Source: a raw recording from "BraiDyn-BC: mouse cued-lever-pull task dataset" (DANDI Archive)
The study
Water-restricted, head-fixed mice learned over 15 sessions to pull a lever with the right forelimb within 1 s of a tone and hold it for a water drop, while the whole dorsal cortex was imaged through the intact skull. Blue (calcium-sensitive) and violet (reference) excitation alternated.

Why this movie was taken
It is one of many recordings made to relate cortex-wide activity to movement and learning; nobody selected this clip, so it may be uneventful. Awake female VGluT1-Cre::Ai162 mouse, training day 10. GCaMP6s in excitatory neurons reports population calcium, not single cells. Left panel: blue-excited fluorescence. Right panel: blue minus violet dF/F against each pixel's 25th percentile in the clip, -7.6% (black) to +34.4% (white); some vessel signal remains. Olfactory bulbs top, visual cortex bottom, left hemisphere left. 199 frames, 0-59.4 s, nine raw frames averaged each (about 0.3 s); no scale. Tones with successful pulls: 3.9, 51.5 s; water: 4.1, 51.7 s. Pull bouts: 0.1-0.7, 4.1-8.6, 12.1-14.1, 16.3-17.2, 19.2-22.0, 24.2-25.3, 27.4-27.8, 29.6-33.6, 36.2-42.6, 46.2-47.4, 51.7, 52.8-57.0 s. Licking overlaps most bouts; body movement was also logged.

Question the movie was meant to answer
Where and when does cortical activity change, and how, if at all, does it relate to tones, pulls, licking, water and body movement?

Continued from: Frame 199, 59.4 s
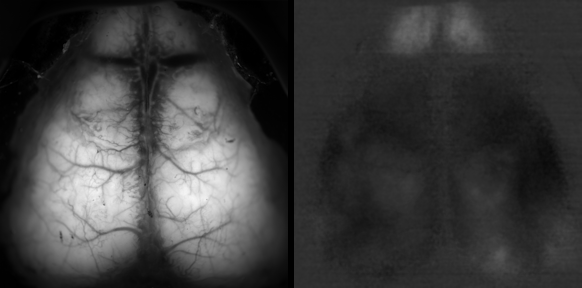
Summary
Excitatory neurons in the dorsal cortex work as a linked two-hemisphere network. GCaMP6s shows it alternating between frontal-lateral, somatosensory and visual states.
- Frontal-lateral activation is brief and usually bilateral, mostly near bout onsets (0.0, 12.0, 19.2, 27.0, 29.4-29.7 s). It precedes several bouts, but builds after onset at 36.2 s, and its largest example rises without a pull from 49.5 s and peaks at 51.0-51.3 s. It never lasts through a long bout.
- Mid-lateral and posteromedial patches, probably limb and trunk somatosensory cortex, often follow and persist (peak 32.1-32.4 s; 38.4-42.3 s), fitting body feedback. The left forelimb area stands out most after the second reward (to 55.5 s).
- Somatosensory troughs form in many pauses (10.2, 18.6, 26.7 s; shallower at 36.0 s), while visual cortex sometimes activates on one or both sides (11.7, 26.7 s). At 59.4 s most cortex is low, with weak posterior foci.

Raw fluorescence falls clearly in the troughs at 3.3, 18.6 and 26.7 s, so reduced drive probably explains most of them; those at 10.2-12.0 and 23.4 s owe much of their depth to a raised reference signal. The sharp rises are present in raw fluorescence, without measurable brain movement, and fall at rates GCaMP6s allows. "Low" is relative to each pixel's own baseline.

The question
The movie answers partly. Frontal-lateral cortex changes near movement onsets, somatosensory cortex during bouts, and troughs follow. Timing varies, so this is association, not cause. Left-sided somatosensory activity at 16.8, 20.7 and 54.9 s best fits right-forelimb feedback; most other activity is bilateral or right-biased.

Tone: visual cortex on both sides rises in the frame spanning the first tone and peaks at 4.2 s, but does not burst at the second, when frontal-lateral activity is already falling. With two trials, and pull and water within about 0.2 s of each tone, their effects cannot be fully separated.

Licking: frontal-lateral rises at 27.0, 29.4 and 50.4 s precede the first lick contact, and somatosensory patches at 32.1 and 38-42 s continue after licking stops, so contact licking alone explains neither.

Body movement: across the 2 s load-sensor means, posteromedial somatosensory and retrosplenial cortex and the olfactory bulbs follow body movement (r about 0.8, 0.7 and 0.65), whereas frontal cortex does not (about 0.1). The brief events at 19.2, 27.0 and 29.7 s fall in intervals of below-average body movement. Pulling and body movement rise together (r about 0.7), so their contributions stay mixed.

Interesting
1. Cortex was in a trough before one successful pull (3.3 s) and near its maximum before the other (51.0 s). Success may not require one preparatory state. Confidence is low, with two trials; relate pre-tone activity to outcome and reaction time across sessions, including misses.

2. Visual and far-lateral foci switch sides: visual cortex favours the right at 11.7 s and the left at 28.8 s, while the lateral focus is right at 44.7 s and left at 45.6 s. The right lateral focus mirrors the site that right-whisker stimulation favours in this mouse under anaesthesia, so one-sided whisking could drive it. I am fairly sure of the switching, unsure of the cause; film face and eyes, then trim whiskers or test in darkness.

3. The olfactory bulbs often change separately from cortex, bright at 9.6, 57.0 and 59.4 s while much of cortex is low. Their signal is almost entirely in raw fluorescence, so blood correction does not create it; sniffing during body movement could. I am confident of the dissociation, not its source; record breathing and image GFP or calcium-independent controls.

